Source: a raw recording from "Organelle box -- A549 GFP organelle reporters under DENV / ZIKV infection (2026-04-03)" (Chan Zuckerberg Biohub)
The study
Live human lung adenocarcinoma cells (A549), each well carrying one GFP-tagged organelle marker, were imaged in 3D every 6 h on a spinning-disk confocal, in two uninfected wells, one dengue-infected well and one Zika-infected well.

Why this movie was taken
It is one field of many in a systematic collection pairing organelle reporters with label-free images under infection; it was not chosen for what it shows, and may be uneventful. This field is from dengue well C1. Left panel: GFP-tagged LAMP1, a marker for lysosomes, as the archive's maximum projection, which may not span the cells' whole depth; shown with gamma 0.7 and fixed contrast, so the brightest parts can saturate. Right panel: label-free phase of the same field, one plane, reconstructed from brightfield. No channel reports which cells are infected. 0.352 µm per pixel. Only 4 frames, at 0, 6, 12 and 18 h after the first frame; filming began a few hours after virus was added (exact time and dose not given). Cells can move, divide or detach unseen between frames. No correction for bleaching, drift or focus was added. Other fields of this well may overlap and are not independent replicates; Zika and uninfected fields serve for comparison.

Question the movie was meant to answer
Do the distribution and brightness of the LAMP1 signal, and the shape and number of the cells, change over 18 h in a dengue-exposed well, and if so how?

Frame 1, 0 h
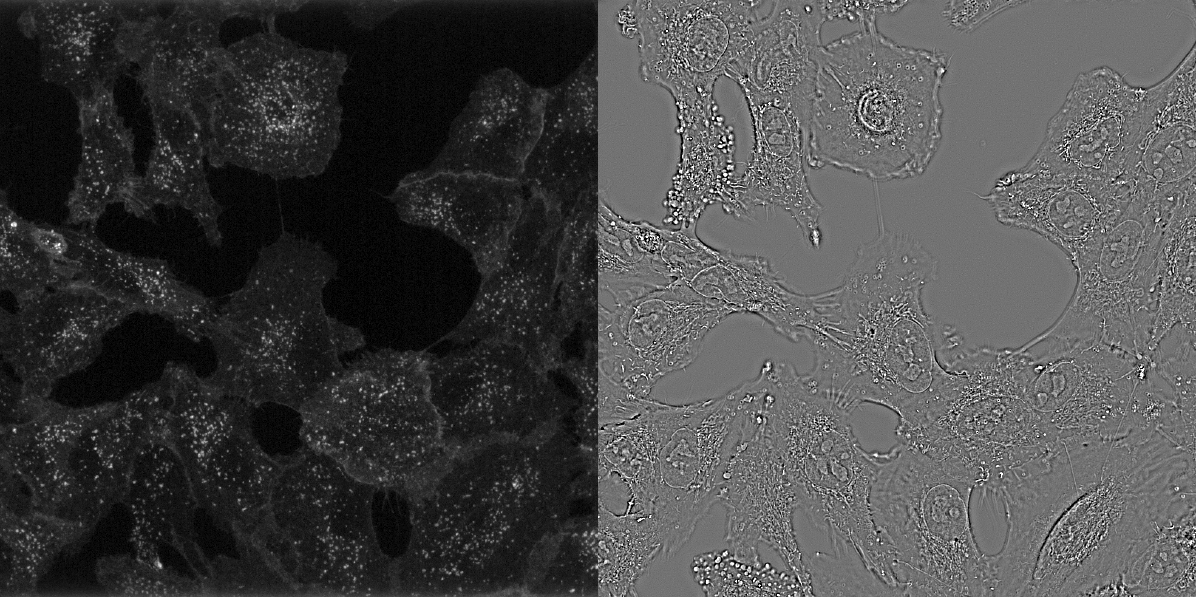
These A549 lung epithelial cells sort LAMP1, a heavily glycosylated membrane protein, through the Golgi to late endosomes and lysosomes, partly by way of the plasma membrane. Lysosomes digest endocytosed and autophagic cargo, and motors carry them along microtubules between the nucleus and the periphery. From other work, dengue enters by clathrin-mediated endocytosis, fuses mostly from late endosomes (PMC2592694), and replicates on remodelled ER. Infection could therefore alter lysosome number, position or LAMP1 level, through autophagy, trafficking or stress.

At this first time point, some hours after virus was added, the cells look largely healthy: flat, spread and adherent, with clear nuclei in phase and gaps over roughly a quarter of the field. Each carries many small, separate LAMP1 puncta. They crowd around the nucleus in the broad cell near the top and scatter more widely in many neighbours. Fainter LAMP1 along cell borders and a thin intercellular thread probably reflects a plasma-membrane pool, perhaps raised by the tag's expression. The thread could be a retraction fibre or a membrane bridge.

Cells already differ. One below centre has stronger diffuse LAMP1 than its neighbours, from higher tag expression or greater thickness. A narrow cell at upper left and one at the bottom edge carry round refractile beads, which in the narrow cell line its margins, so blebs or folded membrane fit better there than lipid droplets. Beaded cells also occur in an uninfected well at this time. None of this identifies infected cells, so this frame is a within-field baseline, not an uninfected one.

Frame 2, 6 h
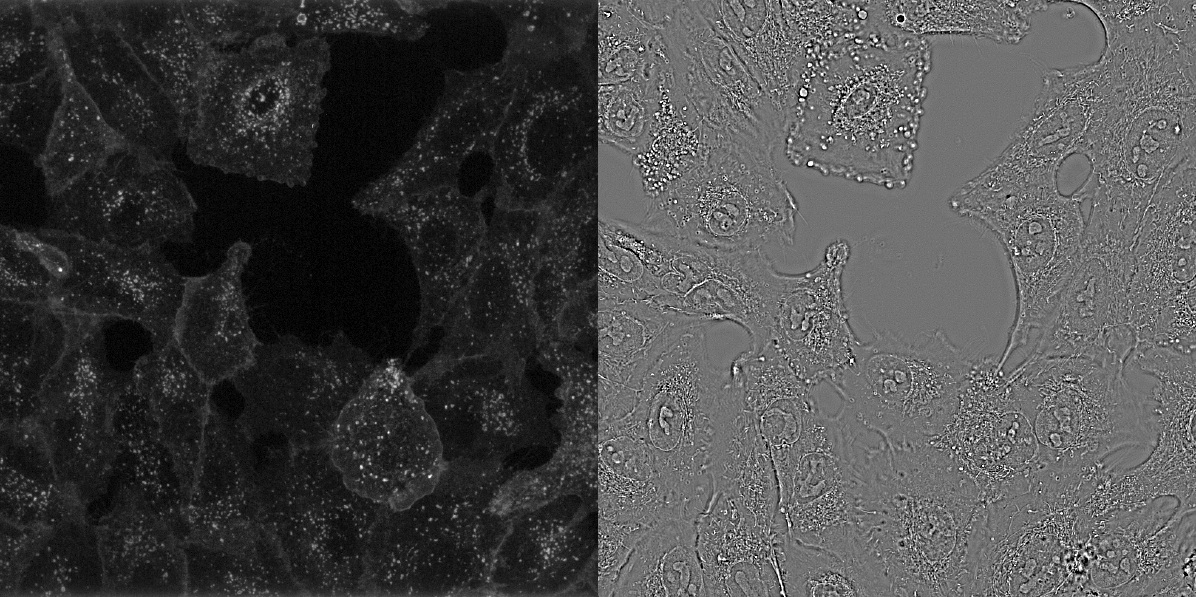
The A549 cells have mainly rearranged: they crawl and reshape, narrowing gaps on the left so that open space falls from about 23 to 15% of the field, while the central space stays open, bordered by a smooth concave edge that suggests contractile tension. The thread to the broad upper cell is gone. Near its lower end sits a compact cell with a blunt protrusion and LAMP1-marked borders; a six-hour gap leaves its identity uncertain.

The broad cell, probably the same one, keeps its lysosomes crowded around the nucleus, with about half of the LAMP1 signal near the nucleus still within 10 µm of its centre. The nucleus now stands out more clearly as a dark hole, but this is not a measurable inward shift. What has changed is its edge: round refractile beads now line the margin, where there was a thick, ruffled rim. The beads may be blebs or folded membrane at a retracting edge. An uninfected well shows similar bead-lined cells, so the beads are not specific to dengue.

Below centre, the cell with stronger diffuse and border LAMP1 stays conspicuous, perhaps because it is thicker or expresses more tag. Its puncta are brighter than before, and many have gathered at one tapered end beside refractile granules. Most cells retain separate puncta and intact nuclei, with no obvious cell loss; a modest fall in bright puncta across the field also occurs in uninfected wells. Dengue cannot be assigned as the cause of these changes.

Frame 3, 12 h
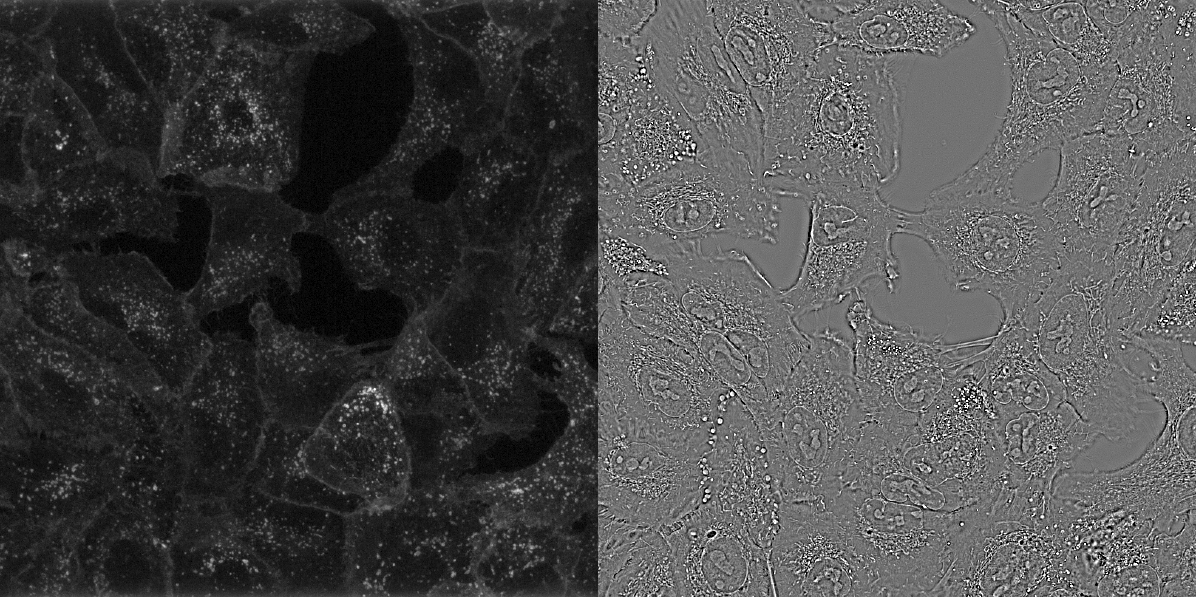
The A549 cells are closing the central gap by migrating and spreading into it, and open space falls to about 8% of the field. A cell now sits in the middle of the former space, touching the broad upper cell and reaching its right-hand neighbour by a narrow bridge. A cell below carries a similar blunt knob to the earlier compact cell, but is flatter and pulls out straight fibres toward its neighbour. Which cell moved where is uncertain across six hours.

The broad cell has lost its marginal beads and has a smoother edge with LAMP1-marked folds, while its lysosomes scatter more widely around the nucleus than at either earlier time. The loss of beads favours a passing contraction or shape change over progressive damage, and the outward scatter may simply follow the cell's respreading. Beads now line a border at lower left, so they probably accompany edge remodelling.

The bright cell below centre stays bright and keeps its lysosome cluster at the end near the refractile granules, while its puncta have brightened again as those of its neighbours dim slightly. Local transport, extra thickness or more LAMP1 per lysosome could each explain this. Elsewhere puncta remain separate and no widespread cell loss appears. Bright puncta are sparser than at the start, but uninfected wells show the same decline, so the field shows no clear dengue effect.

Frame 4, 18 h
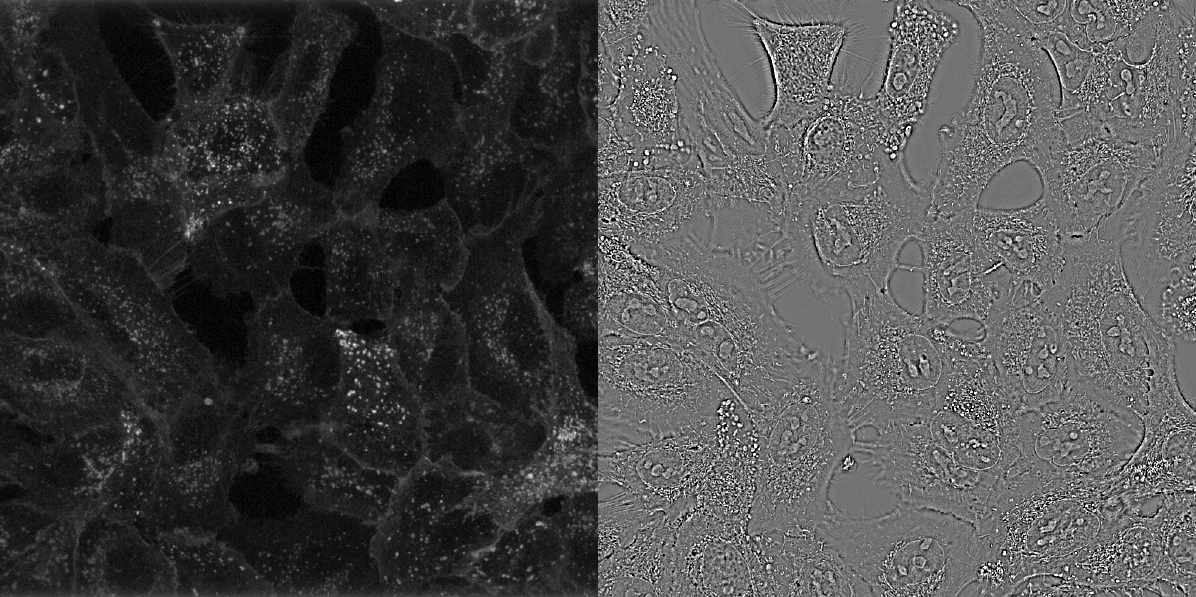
The A549 cells have spread and crawled across much of the central gap, leaving smaller holes crossed by thin strands. New openings at the upper left and below centre suggest that they are redistributing as well as filling space. Near the top, one cell has drawn into a concave-sided shape with fine retraction fibres, and a narrow neighbour carries marginal beads, consistent with actomyosin pulling against remaining adhesions. The broad cell, if correctly followed, keeps abundant lysosomes, now scattered wider around its nucleus. A LAMP1-rich cluster lies at a tapered tip beside stretched fibres, in this cell or an adjoining one.

The bright cell below centre, probably the same one, continues its change: its puncta are brighter still, about twice as bright as those of its neighbours, while its diffuse LAMP1 is weaker. They look coarse, but their width, near 0.8 µm, is close to the resolution of the image and no greater than in neighbours, so swelling or fusion is not shown. More LAMP1 per lysosome, undigested cargo, unresolved clusters or flattening could explain it.

Most neighbours keep small puncta and intact nuclei, and more nuclei are in view than at the start. Across the field, bright puncta per cell area are about 45% fewer than at 0 h, while typical LAMP1 signal over the cells has hardly changed. Uninfected fields lose as many, so bleaching, focus or a denser culture is likelier than dengue. This field therefore shows motility, crowding and one cell-specific change, not a demonstrable dengue effect.

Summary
A549 cells deliver LAMP1 to late endosomes and lysosomes, which digest cargo and move along microtubules; dengue, from other work, enters through this endosomal route (PMC2592694). At 0 h the cells were spread around a large central gap, with many small LAMP1 puncta and weaker signal at cell borders. The broad upper cell, probably the same one throughout, kept its lysosomes around the nucleus at 0 and 6 h, and carried marginal beads at 6 h. By 12 h its beads were gone and its lysosomes more dispersed, and they stayed dispersed at 18 h, favouring a shape change over progressive damage. Meanwhile cells crawled into the gap, bridging it at 12 h and breaking it into smaller holes by 18 h, while openings formed elsewhere and some cells drew out retraction fibres. One cell below centre, conspicuous for diffuse LAMP1 from 0 to 12 h, had steadily brighter puncta at each time point and weaker diffuse signal at 18 h. Most neighbours kept small puncta and intact nuclei.

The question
Yes, some things changed, but none can be tied to dengue. Typical LAMP1 signal over the cells stayed nearly level, while bright puncta per cell area fell by about 45% over 18 h. Three uninfected fields from two wells lost 46 to 62%, so bleaching, focus, or a thicker or more crowded culture is a likelier cause than infection. Local changes are clear: lysosomes dispersing in the broad cell after 6 h, and puncta brightening in one cell against this general decline. Cell shape changed repeatedly. Open space fell from about 23 to 6% of the field, as it did in uninfected fields, and visible nuclei rose from roughly 20 to 30, so there was no net loss; migration and division cannot be separated at six-hour intervals. A per-cell dengue effect remains possible and would need infection labelling.

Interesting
1. The bright cell's puncta roughly doubled in brightness over 18 h, while its neighbours' dimmed, in a cell also rich in refractile granules. Its lysosomes may have gained LAMP1, retained cargo or lain closer together; the puncta are too near the resolution limit to show swelling. An uninfected well also has a cell with coarse, bright puncta. The brightening is clear, the cause is not, and tracking is probable only. Frequent imaging with a pH or protease probe, dextran and viral-antigen staining would test this.

2. Bead-lined margins were present from 0 h and appeared in different cells at different times, and the broad cell gained and lost its beads within 12 h. They also occur in an uninfected well. They may be reversible blebs or folded membrane at contracting edges. I am moderately confident of reversibility, less so of mechanism. Minute-scale imaging with a membrane and actin marker, with and without a myosin inhibitor, would test this, alongside a death dye.

3. LAMP1 gathered at tapered cell tips: in the bright cell from 6 h, and beside stretched fibres near the broad upper cell at 18 h. A cell in an uninfected well does the same, so this probably belongs to cell shape and polarity. Lysosomes may be delivered there to supply membrane or help release adhesions, or membrane may simply be folded. Confidence is low; paxillin co-imaging and surface LAMP1 staining would distinguish these.

